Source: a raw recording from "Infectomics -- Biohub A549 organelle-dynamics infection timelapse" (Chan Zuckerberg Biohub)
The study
Live A549 human lung adenocarcinoma cells carrying fluorescent reporters are filmed over time on Mantis, a combined label-free and light-sheet microscope. With this marker the archive holds 45 fields of Zika virus infection at MOI 5 (five wells) and 9 uninfected control fields (one well).

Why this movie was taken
It is one infected field of a systematic collection on organelle dynamics during infection, not chosen for what it shows. Left panel: fluorescence, green = SEC61B (endoplasmic reticulum), magenta = pAL17 (viral infection reporter). From general knowledge, not the record, such sensors are anchored in the endoplasmic reticulum and are designed to move into the nucleus when cut by the viral protease. Right panel: label-free phase of the same field, one plane. 57 frames, 30 min apart, from 5 h to 33 h after infection (taking the archive's time as that of the first frame); 0.260 µm per pixel. Nine frames are empty and shown black. Fluorescence is a projection that may miss part of the cell depth, shown with gamma 0.7; bright parts can saturate. Bleaching, drift and focus are uncorrected.

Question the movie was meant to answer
Do the distribution of the endoplasmic reticulum marker, the location of the reporter signal and the shape of the cells change over time after Zika virus is added, and if so when and in which cells?

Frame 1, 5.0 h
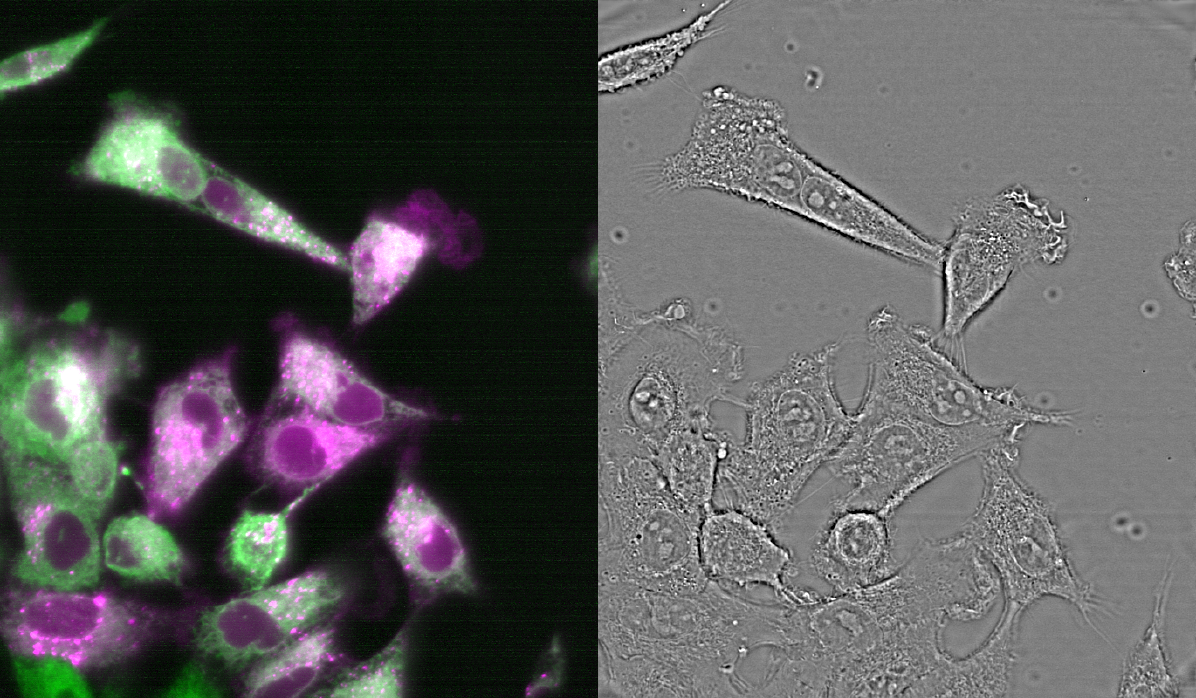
These A549 lung epithelial cells carry SEC61B, a translocon subunit that marks the endoplasmic reticulum (ER), the membrane where secretory and membrane proteins are made. Zika depends on the same membrane: after endocytic entry, its RNA is translated there into one polyprotein, cut by host proteases and viral NS2B-NS3, and in other work the virus remodels ER into replication compartments, often packed beside the nucleus. If pAL17 works like similar sensors, protease activity should release it from the ER into the nucleus, so the film can ask which cells switch, when, and whether their ER and shape change too.

At 5 h most cells look healthy: they are spread, with ruffling lamellae, fine retraction fibres and distinct nucleoli. Their ER fills the cell body, outlines several nuclei and is densest to one side of the nucleus, with no obvious infection-specific compaction. pAL17 overlaps the ER and also sits in puncta, perhaps endolysosomal. Many nuclei already contain it, and it reaches a thin lamella where SEC61B is scarce, suggesting that some reporter is soluble. That is probably baseline leakage, since protease is usually scarce this early, though early cleavage remains possible. Expression varies widely between cells, so each must be judged against its own starting state.

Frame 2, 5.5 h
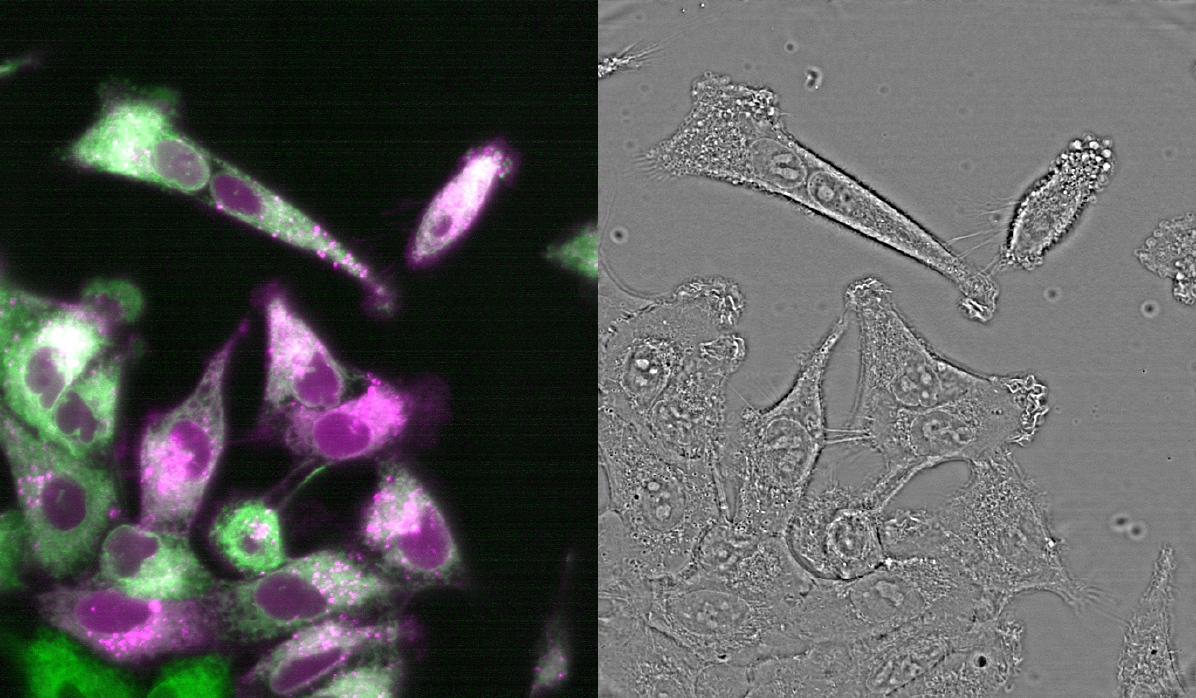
The cells are mainly migrating, and nothing yet marks a viral switch. The cell that touched the tip of the elongated neighbour has let go, lost its broad pAL17-filled lamella and narrowed into a spindle with blebs at its far end, leaving only fine retraction fibres between them. The neighbour's freed tip now carries a small ruffle. Separation followed by new protrusion resembles contact inhibition of locomotion, in which actin and adhesion are reorganised after cells meet, although cytoskeletal tension alone could pull them apart.

The ER follows these shape changes: in the cell extending a long process within the cluster, SEC61B forms an open tubular mesh reaching into the process, probably drawn out along microtubules. The small rounded cell keeps its ER-containing tether.

pAL17 remains in ER, puncta and nuclei, with no convincing nuclear gain in cells that can be followed. The denser juxtanuclear signal in some cells more likely reflects repositioned organelles than replication compartments.

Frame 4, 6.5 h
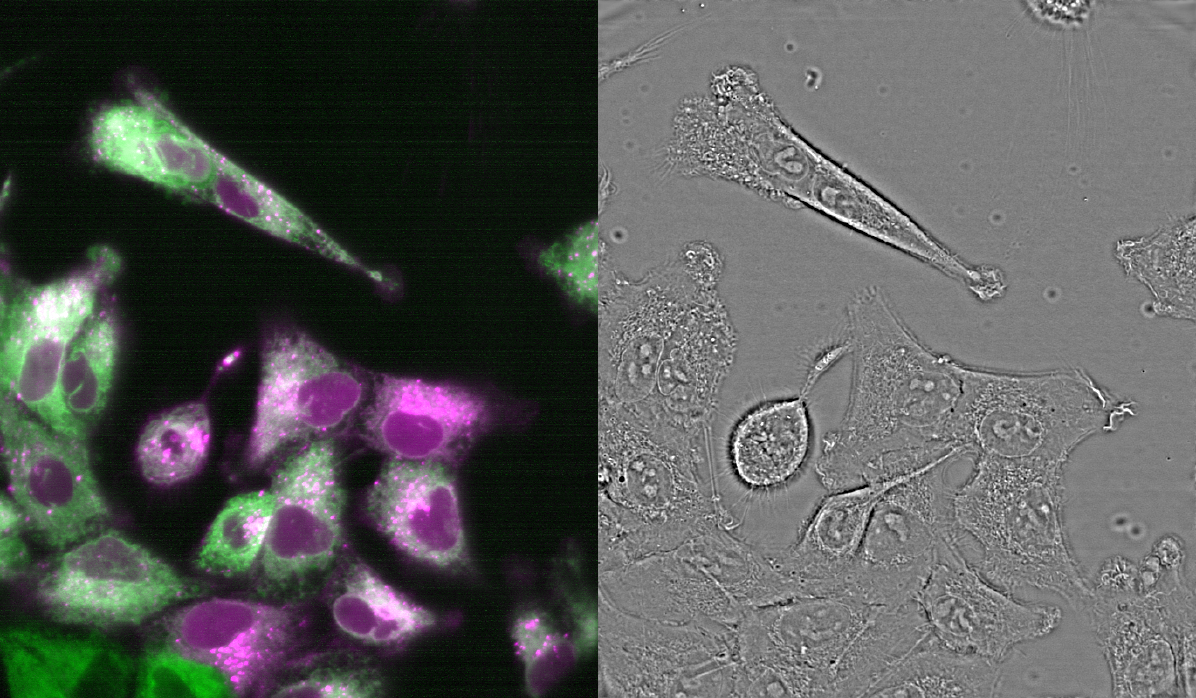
One cluster cell, the one with the long process, now rounds up, most likely entering mitosis. At 6.0 h it was still spread with a recognisable nucleus. By 6.5 h it is nearly spherical and fringed with fine retraction fibres, and its process has thinned to a strand with a swollen, pAL17-rich tip. Its SEC61B mesh has become curved, layered ER around a centre with no clear nuclear outline. In other dividing cells, adhesion loss and cortical tension drive rounding while ER is pushed outward and nuclear-envelope breakdown frees soluble nuclear proteins. Detachment or early death remains possible; daughter cells would settle it.

The spindle cell first extended a broad, pAL17-filled lamella away from the former contact and has now probably reached the field edge, trailing retraction fibres. This strengthens the contact-inhibition reading. The small cell spreads against its neighbour, and SEC61B is no longer evident in its tether, though the process persists.

No cell shows a convincing nuclear pAL17 gain, so these changes look like ordinary division and migration.

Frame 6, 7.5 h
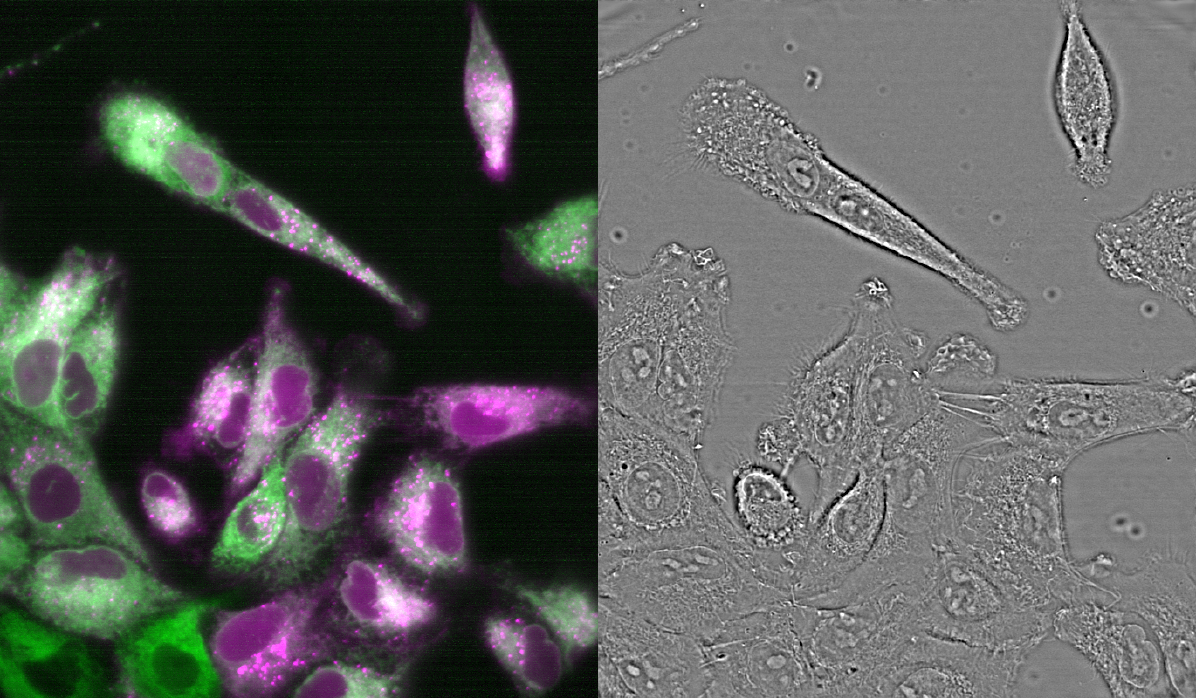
The rounded cell has divided, confirming the mitosis reading. By 7.0 h two daughters lay in its place: one already flattening where the swollen process tip had been, the other still compact. The division axis therefore ran roughly along the old process, and the retained adhesion probably gave the first daughter a foothold. In that daughter the ER was an open mesh with only vague nuclear outlines. By 7.5 h SEC61B rims a distinct nucleus in each daughter, and pAL17 fills both. This fits envelope reassembly followed by import of a soluble reporter pool, so nuclear pAL17 here need not mean viral cleavage.

The pAL17-rich cell beside the cluster pulls outward, stretching into a thin shape with retraction fibres still anchored to its neighbours, while a ruffling protrusion enters the gap. Probably the same spindle cell returns from the field edge, pAL17-rich end first, so its earlier escape was not persistent.

Elsewhere nuclear pAL17 and ER layout hold steady: no viral switch yet.

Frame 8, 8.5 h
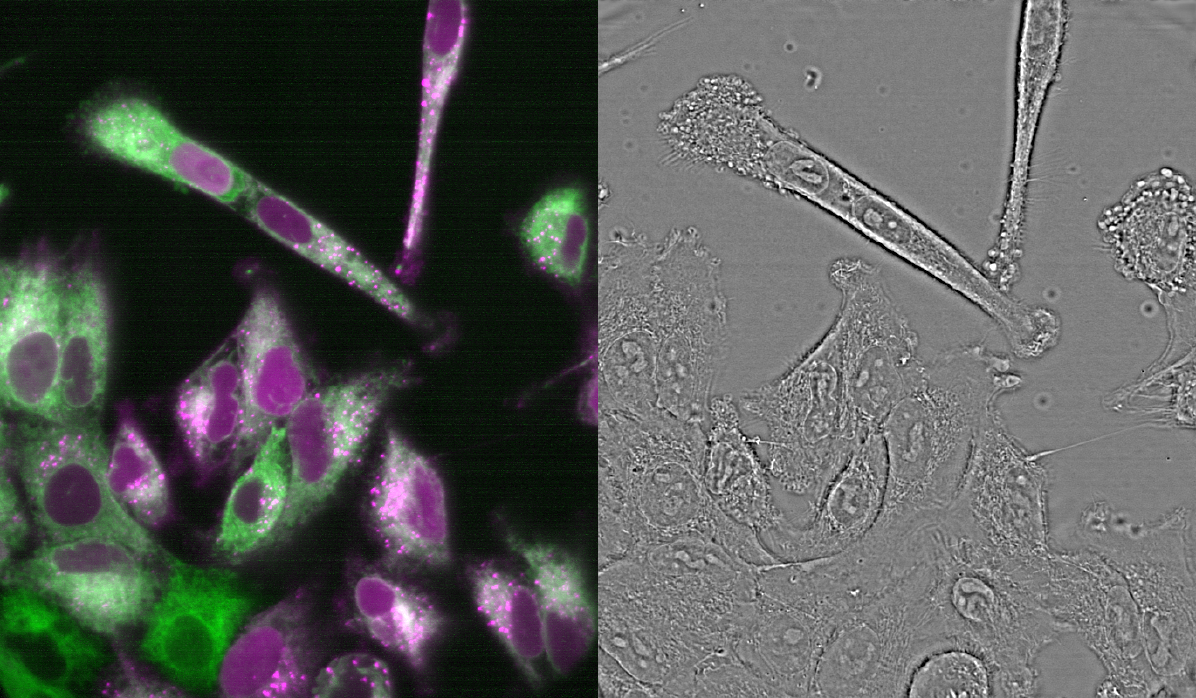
The spindle cell has returned to the neighbour it left: it stretches a long process, and by 8.5 h its pAL17-filled ruffle meets the neighbour's tip. SEC61B runs almost to that ruffle and pAL17 puncta line the shaft, as if organelles were spread along microtubules. The earlier separation therefore was not lasting avoidance. The pAL17-rich cell beside the cluster keeps moving outward, leaving a thin strand.

Another cell, at the lower edge, is probably entering mitosis. At 8.0 h it had a pAL17-filled nucleus; by 8.5 h it is round, with ER and puncta around a centre lacking a clear nucleus, as expected if envelope breakdown released the reporter. The cell near the right edge also compacts and blebs, but its nucleus remains outlined, so retraction or early stress fits as well as division.

The small rounded cell flattens by 8.0 h, and its nucleus, now easier to see, contains pAL17, which spreading could explain. A more telling gain is in the broad, ER-rich member of the elongated pair: its nuclear pAL17 rises by about a fifth from 7.5 to 8.5 h while its cytoplasm stays level. Early protease release is possible, though one step is not proof.

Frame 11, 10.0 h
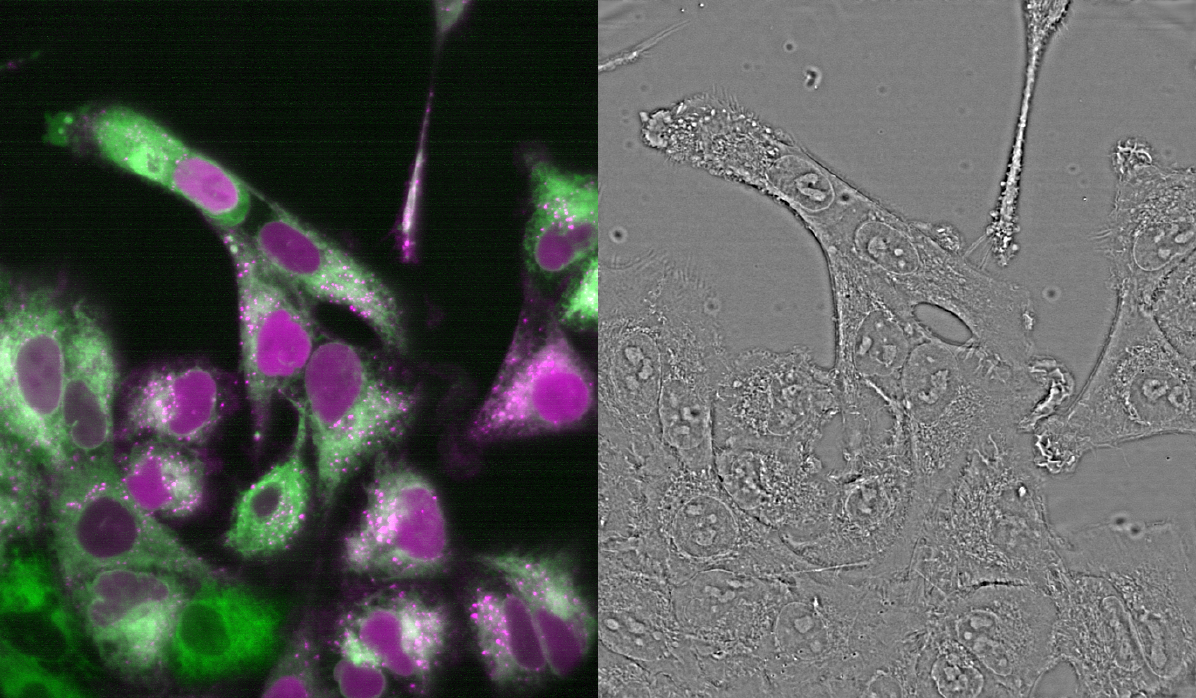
Reporter begins to leave the ER for the nucleus in some cells while the cluster keeps closing its gaps. In the pair's broad, ER-rich cell, nuclear pAL17 climbs from about 1.5 to nearly twice the cytoplasmic level between 8.5 and 10.0 h, and in the cluster cell that joins the pair it now exceeds the cytoplasm. The pair's other cell only reaches parity, so timing is cell-specific. A similarly designed sensor began entering nuclei about 8 h after dengue infection and not in mock cells (PMC9640912), so viral cleavage is the likeliest cause, still unproven here.

Migration explains the shape changes. By 9.5 h the cluster cell reaches the pair; by 10 h it is drawn out along it with a smooth, concave free edge, suggesting tension. The spindle cell has withdrawn its nucleus from the field, leaving a thinning, tethered tail. The blebbing right-edge cell has respread, arguing against early death, and below it a pAL17-rich cell enters with no earlier baseline.

The rounded lower-edge cell has flattened, consistent with mitotic exit. By 9.5 h a dense SEC61B patch lies beside a nucleus there and persists, perhaps post-mitotic ER gathering or early remodelling; ER elsewhere stays spread.

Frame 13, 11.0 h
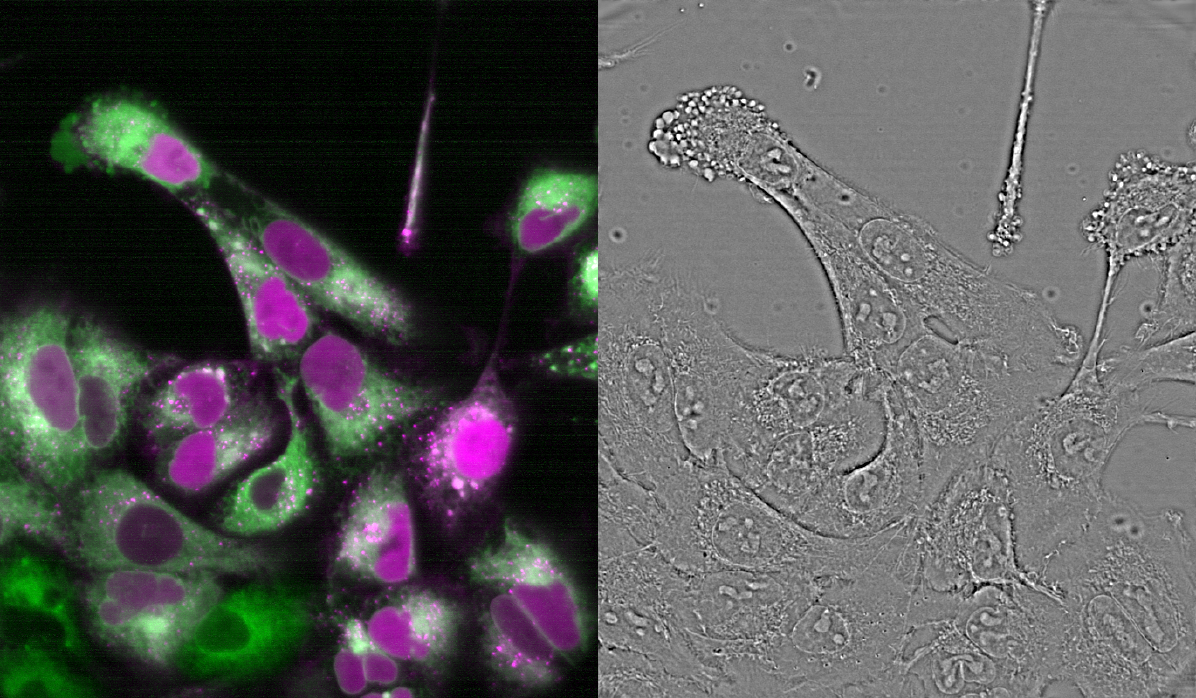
Nuclear pAL17 is now rising in several cells, which fits protease release and import better than chance shape changes. In the concave-edged cell beside the elongated pair, the nuclear level goes from about 1.3 to 1.9 times the cytoplasm between 10.0 and 11.0 h; the pair's ER-rich outer cell keeps the gain it made earlier, and its partner's nucleus starts to brighten. The newcomer changes fastest: its nucleus brightens by half in two half-hour steps while puncta beside it enlarge, but it narrows, nears saturation and lacks an early baseline, so thickening or rising expression could contribute.

In the cell below the cluster's centre, a rounded mass containing SEC61B and pAL17 appears beside the nucleus, which becomes indented. Replication-compartment growth would look like this, but so would organelles crowding as the cell contracts; persistence will help decide.

The outer cell of the pair shortens, drawing its nucleus toward a tip now crowded with blebs, some containing SEC61B. The right-edge cell blebs again, trailing a strand toward the newcomer. Its earlier recovery means cortical contraction remains likelier than death. The small opening beside the pair narrows to a slit, so spreading continues.

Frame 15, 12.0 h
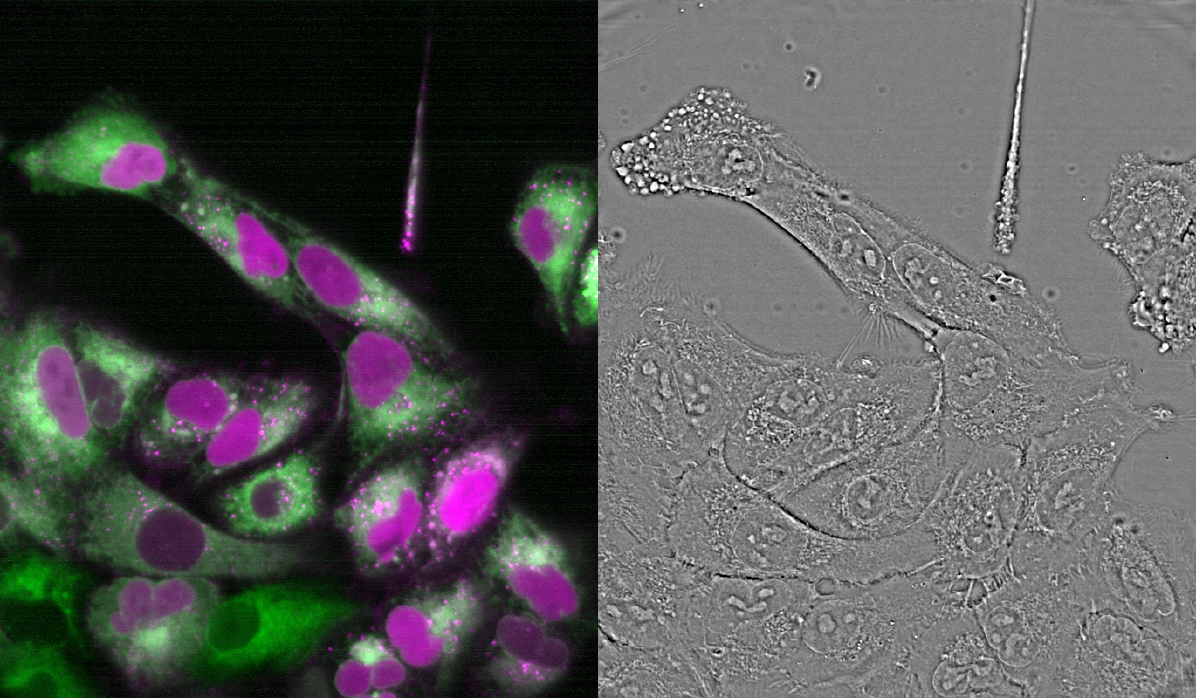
The nuclear shift of pAL17 spreads across the field. By 12.0 h the pair's outer cell and the concave-edged cell hold about 2.5 times more reporter in the nucleus than in the cytoplasm, and the pair's inner cell about twice, from near parity at 10.0 h. Nuclei brighten while ER and puncta dim, which bleaching cannot produce, so viral cleavage is probable. The newcomer's nucleus stays near saturation as it breaks its strand to the right-edge cell and packs against the cell with the juxtanuclear mass.

In that neighbour, nuclear pAL17 also rises, and the mass persists as a group of pAL17-rich bodies with the nucleus bent around it. The cell has flattened, weakening the contraction explanation, yet clustered endolysosomes fit as well as replication compartments, because SEC61B remains spread around the bodies. The small ER-rich cell beside them retracts its tail, and its nucleus has not switched.

The concave-edged cell migrates outward along the elongated pair, leaving a fan of retraction fibres, and the slit closes. The right-edge cell rounds and blebs at 11.5 h, then respreads, again favouring reversible contraction.

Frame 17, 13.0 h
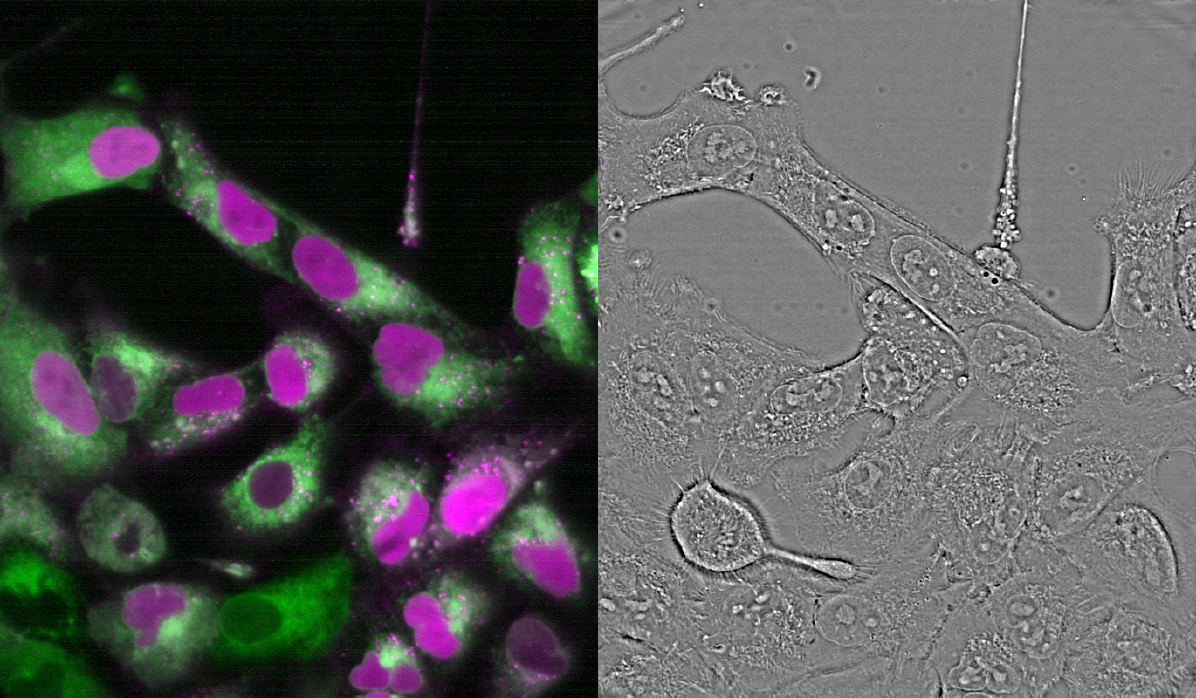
A large, flat cluster cell is now probably entering mitosis. It still has a dim, oval pAL17-containing nucleus at 12.5 h, but by 13.0 h it is round, keeping retraction fibres and one process that ends in a swollen tip. Its SEC61B rings an irregular, darker centre instead of that nucleus, as expected if the envelope has opened and chromosomes exclude ER and reporter. Detachment or death could also round it; daughters would decide.

The reporter shift reaches late converters. In the large cell at the left of the cluster, nuclear pAL17 was level with the cytoplasm at 12.0 h and is over twice it by 13.0 h, mostly because the ER loses reporter. The newcomer's nucleus stays near saturation, and its neighbour's bodies still sit in the bent nucleus's hollow without clear growth or SEC61B compaction while its nucleus gains slightly.

Migration continues to remodel the cluster. One of two adjoining cells sends a faint, pAL17-containing ruffle to the elongated pair by 12.5 h, then draws its nucleus and ER after it. The pair's outer cell loses most blebs and spreads, as does the right-edge cell, which now joins the pair along a concave edge. Both recoveries favour reversible contraction.

